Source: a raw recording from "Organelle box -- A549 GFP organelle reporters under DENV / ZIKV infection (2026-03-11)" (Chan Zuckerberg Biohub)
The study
Live A549 human lung adenocarcinoma cells, each well carrying one GFP-tagged organelle marker, are imaged in 3D every 6 h on a spinning-disk confocal, either uninfected or after dengue or Zika virus is added.

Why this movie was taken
It is one of 9 fields from the dengue well (C5) with GFP-tagged EDC4, a marker for P-bodies; Zika (D5) and uninfected (A5, B5) fields were filmed for comparison. It was not chosen for what it shows and may be uneventful. Left panel: EDC4-GFP, a maximum projection that may not span the cells' whole depth, shown with gamma 0.7 and fixed contrast, so the brightest parts can saturate. Right panel: label-free phase of the same field, one plane. Scale 0.353 µm per pixel. Only 4 frames, at 0, 6, 12 and 18 h after the first; filming began a few hours after virus was added, dose not given. No channel reports which cells are infected. Cells can move, divide or detach unseen between frames. Bleaching, drift and focus are not corrected. Fields of one well may overlap and are not independent replicates.

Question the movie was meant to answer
Does the amount or distribution of EDC4-GFP, or the cells' shape and number, change over 18 h in the dengue well, and do cells differ from one another?

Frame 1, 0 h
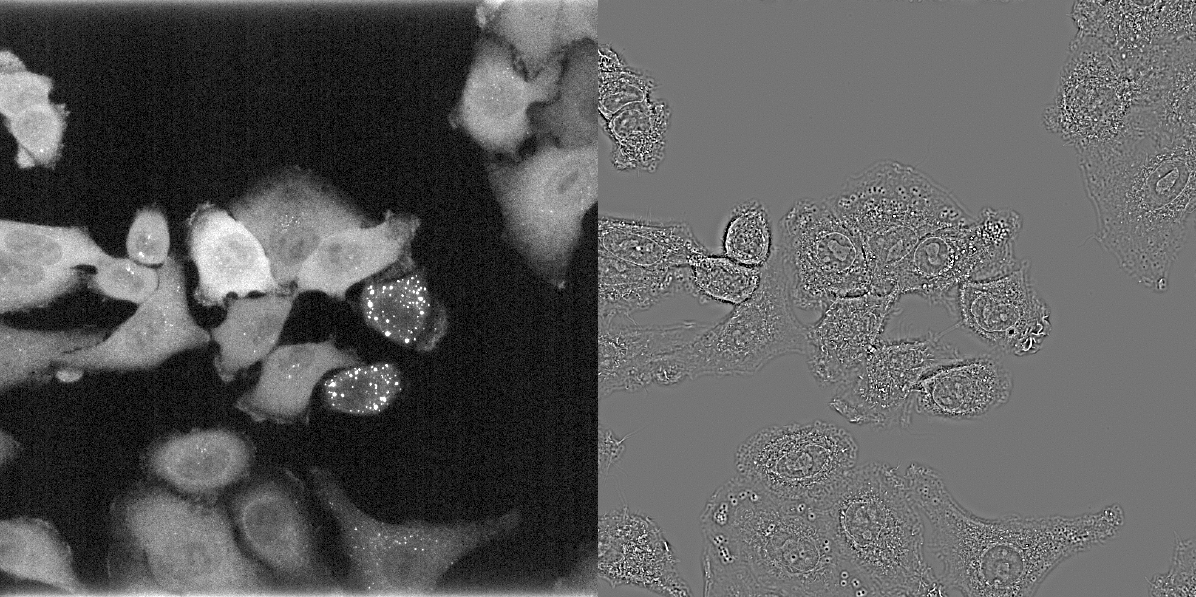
These A549 lung epithelial cells carry GFP on EDC4, the scaffold that helps the decapping enzyme DCP2 and its activator DCP1 work together to remove mRNA caps, exposing transcripts to the exonuclease XRN1. EDC4 exchanges between a dispersed cytoplasmic pool and P-bodies, condensates of decay factors and untranslated mRNA. Dengue's RNA genome is translated and copied at the ER, and in other work its 3′ end stalls XRN1, while flavivirus infection has been reported to reduce P-bodies. The experiment asks whether the EDC4 balance shifts over 18 h.

Already the cells differ sharply. Most hold EDC4-GFP largely dispersed, with few or small puncta and varying total brightness. Two neighbouring cells instead pack many bright P-body-like foci against a dim cytoplasm, so much more of their EDC4 is condensed. This could reflect stress, translational state, cell cycle or unequal reporter expression; with no infection marker and only hours of exposure, it cannot be assigned to dengue.

Most cells are spread, attached in loose islands with open space around them, and show intact nuclei with nucleoli in phase. One foci-rich cell has a ruffled or blebbed edge. Two small, compact neighbours may be recent daughters, though no division was seen. There is no widespread cell death yet.

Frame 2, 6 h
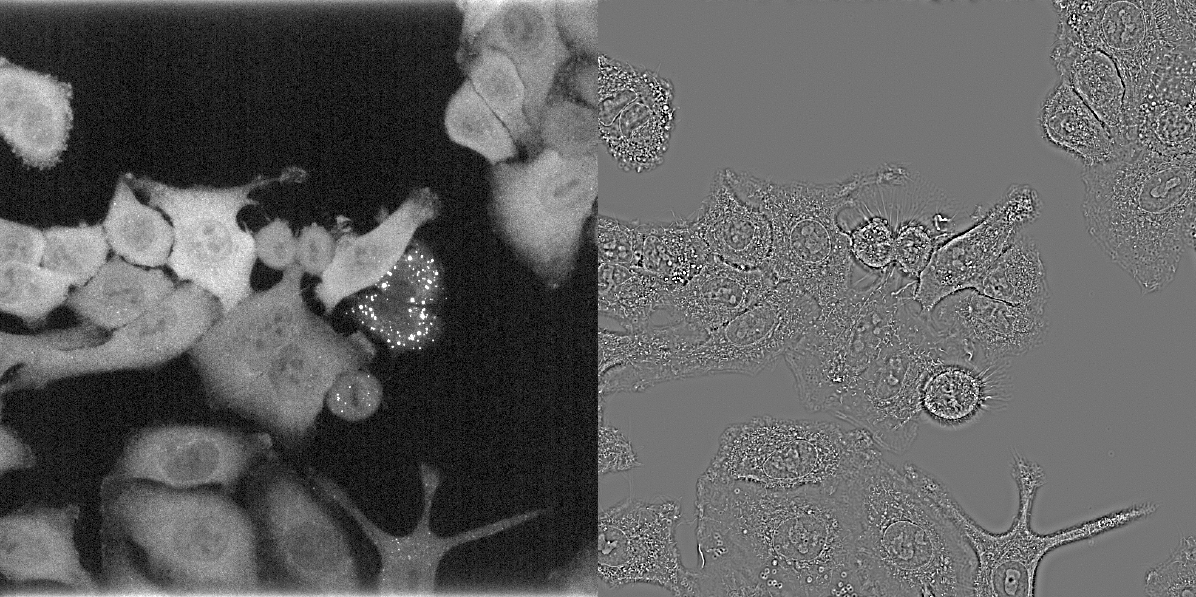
The cells are still cycling several hours after dengue was added, and mitosis gives one cell-specific reason for EDC4 to leave condensates. Where one of the two foci-rich cells sat, there is now a rounded cell held by radiating retraction fibres, with a bar excluding EDC4-GFP across its middle, probably a metaphase plate. If it is the same cell, it has gone from about 30 detectable foci to roughly ten small ones in a brighter diffuse pool. P-bodies disassemble in mitosis in other human cells (PMC3534667), so this loss need not be viral. Two small, touching round cells, also with retraction fibres and no clear foci, are probably newly divided daughters.

The other foci-rich cell has probably already divided unseen: its place now holds two flattened nuclei with a cell boundary between them in phase, and both sides carry many foci. The condensed state is therefore present on both sides of a division.

The diffuse majority has lost about half of its small puncta per cell area. Foci-rich neighbours stay sharp, so defocus of the whole field is unlikely, and cells in uninfected wells lose small puncta over the same interval, so dengue is not needed to explain it. Cells have also migrated and reshaped; one near the lower edge now extends thin arms.

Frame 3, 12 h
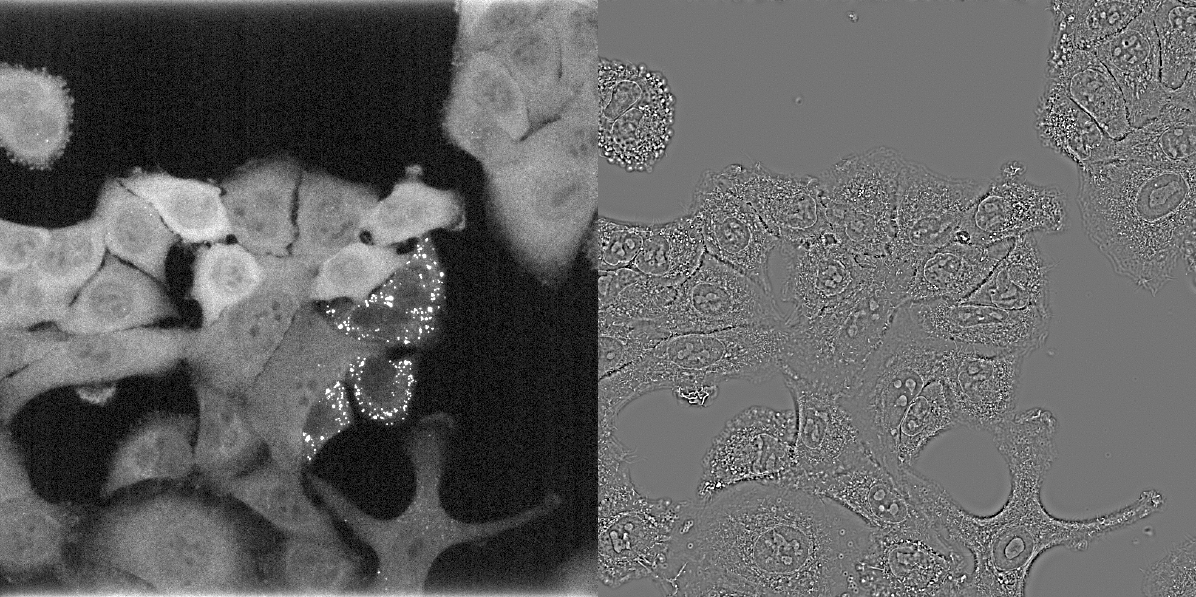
The foci-rich state survives division, and EDC4 re-condenses within 6 h of a mitosis. Where the rounded metaphase-like cell sat, there are now two spread cells with interphase nuclei, almost certainly its daughters, and both pack many bright EDC4-GFP foci around the nucleus against a dim cytoplasm. This supports the earlier reading that the loss of foci was mitotic and reversible. The other foci-rich pair still shows two nuclei separated by a boundary in phase, and both of its cells keep their foci, making four foci-rich cells.

Two bright, diffuse cells nearby have likewise each been replaced by a similarly bright, diffuse pair, and the two small round daughters have probably spread into the medium-bright neighbours between them. Diffuse cells thus seem to yield diffuse daughters. In U2OS cells the number of P-bodies in a mother does not predict that in its daughters (PMC3534667), so what is inherited here is more likely reporter expression or a stable cell state than the foci themselves. Such a lineage difference explains the pattern more simply than dengue, though daughters could also inherit infection. The population is dividing and filling space, with no widespread death or general loss of large foci.

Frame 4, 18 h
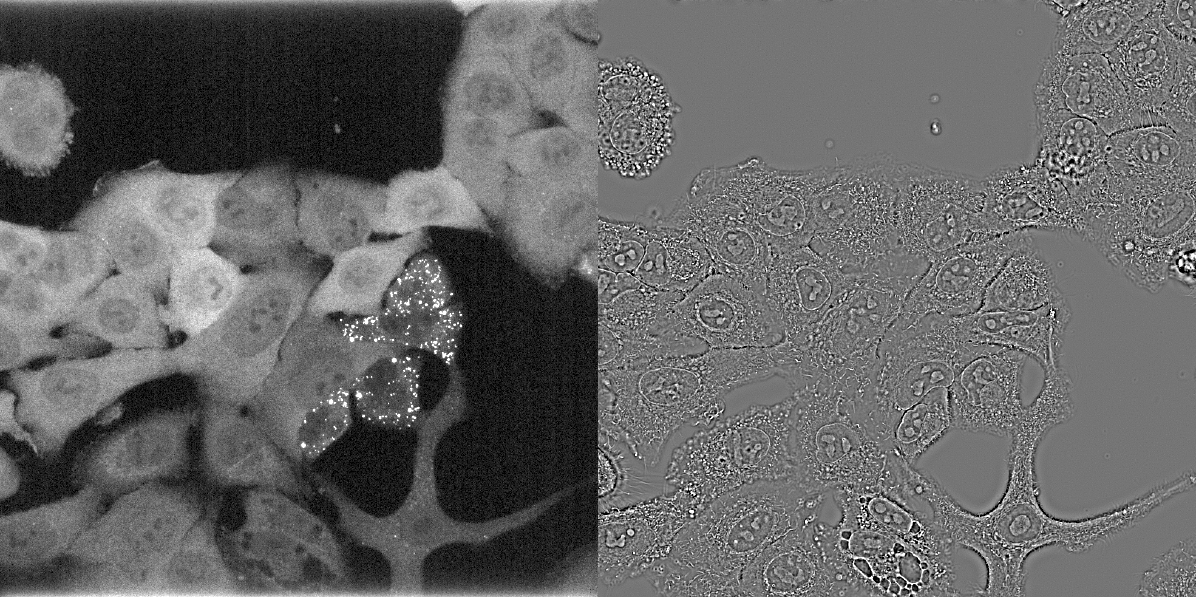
The two EDC4 states hold through 18 h. All four foci-rich cells keep many bright P-body-like foci against a dim cytoplasm, while their neighbours stay largely diffuse. A cell in an uninfected well also keeps a dense set of foci for 18 h, so this state can exist without virus. Persistence and that control favour a stable, heritable difference in reporter or cell state over a spreading viral effect, though infection status remains unknown.

The new event is at the lower edge, where large vacuoles about 2 to 10 µm across crowd around two closely packed nuclei, in either two adjoining diffuse cells or one with two nuclei. The vacuoles exclude EDC4-GFP, as membrane-bound compartments would, and the cytoplasm forms no bright foci. Swollen endolysosomes, macropinosomes or dilated ER could all look like this. Zika can drive ER-derived vacuolation (PMC6971992), but one such site cannot establish a dengue effect here.

Elsewhere the epithelium keeps closing gaps: a bright diffuse cell now bridges to the neighbouring island, and the branched cell has lengthened an arm to the foci-rich group. The large domed cell's place now holds two nuclei, so it probably divided. Most cells look healthy.

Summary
EDC4 supports mRNA decapping and moves between a dispersed cytoplasmic pool and P-bodies. In these A549 cells that balance differs from cell to cell and, for large foci, largely persists. At 0 h most cells hold EDC4-GFP diffusely with a few small puncta, while two neighbours concentrate it in many bright, P-body-like foci against a dim cytoplasm.

By 6 h one of these two has probably already divided, and the other has probably entered mitosis: a rounded cell with a metaphase-like bar has only about ten small foci and a brighter diffuse pool. By 12 h two spread, foci-rich cells occupy its place, so EDC4 re-condensed after division. That makes four foci-rich cells, and all four keep their foci at 18 h. Bright diffuse cells meanwhile gave rise to apparently diffuse pairs, and the diffuse majority lost most of its small puncta, as cells in uninfected wells also did.

The epithelium also grows and closes gaps, joining two islands by 18 h. Large vacuoles surround two adjacent nuclei at the lower edge by then. Widespread death never appears. Dengue's part in any of this is unknown.

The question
Partly. Cells clearly differ, in both EDC4-GFP brightness and condensation, in all four frames. Large foci change reversibly in one probable mitosis (0, 6 and 12 h), with no general loss or gain over 18 h. Small puncta in the diffuse cells fall by about two thirds per cell area, half of that density going in the first 6 h. Four uninfected fields lose them by a half to nine tenths, so the fall is not specific to dengue; its cause, such as growing cell density, recovery from handling or bleaching, is not shown. The diffuse signal itself drops by less than a tenth. Total EDC4 per cell was not measured, and saturated foci make it hard to judge. Cells come to cover over half the field instead of about a third, through division and spreading; uninfected fields fill in too. One cell becomes branched, and one site is vacuolated at 18 h. A foci-rich cell also persists in an uninfected well. Without an infection marker, none of these changes can be assigned to dengue.

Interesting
1. The foci-rich state appears to pass through division (0–18 h). Daughters may inherit a reporter-expression level, a different reporter integration or a stable translational state. In U2OS cells P-body number itself is not remembered across division (PMC3534667). Inheritance is likely, its cause unknown, and only two lineages show it. Filming every 10 minutes, sorting clones, and staining for endogenous EDC4, DCP1A and DDX6 would test this.

2. Foci shrink in the probable mitotic cell at 6 h without vanishing, although P-bodies marked by other proteins were undetectable in mitotic U2OS cells (PMC3534667). Remaining foci could seed P-bodies in the daughters, or be caught midway through dissolving. The reduction is fairly sure if this is the same cell; seeding is a guess. Fast 3D imaging with a DNA dye, plus photoconvertible EDC4, would show whether old foci persist.

3. Large, EDC4-excluding vacuoles crowd around two adjacent nuclei at the lower edge at 18 h. They could be swollen endolysosomes, macropinosomes or dilated ER, from infection or unrelated stress. Similar vacuolated cells appear at 18 h in one Zika field and were not noticed in three uninfected fields, but so few fields cannot link them to virus. LAMP1, dextran and ER markers with dengue NS3 or dsRNA staining, compared across more uninfected fields, would separate these.

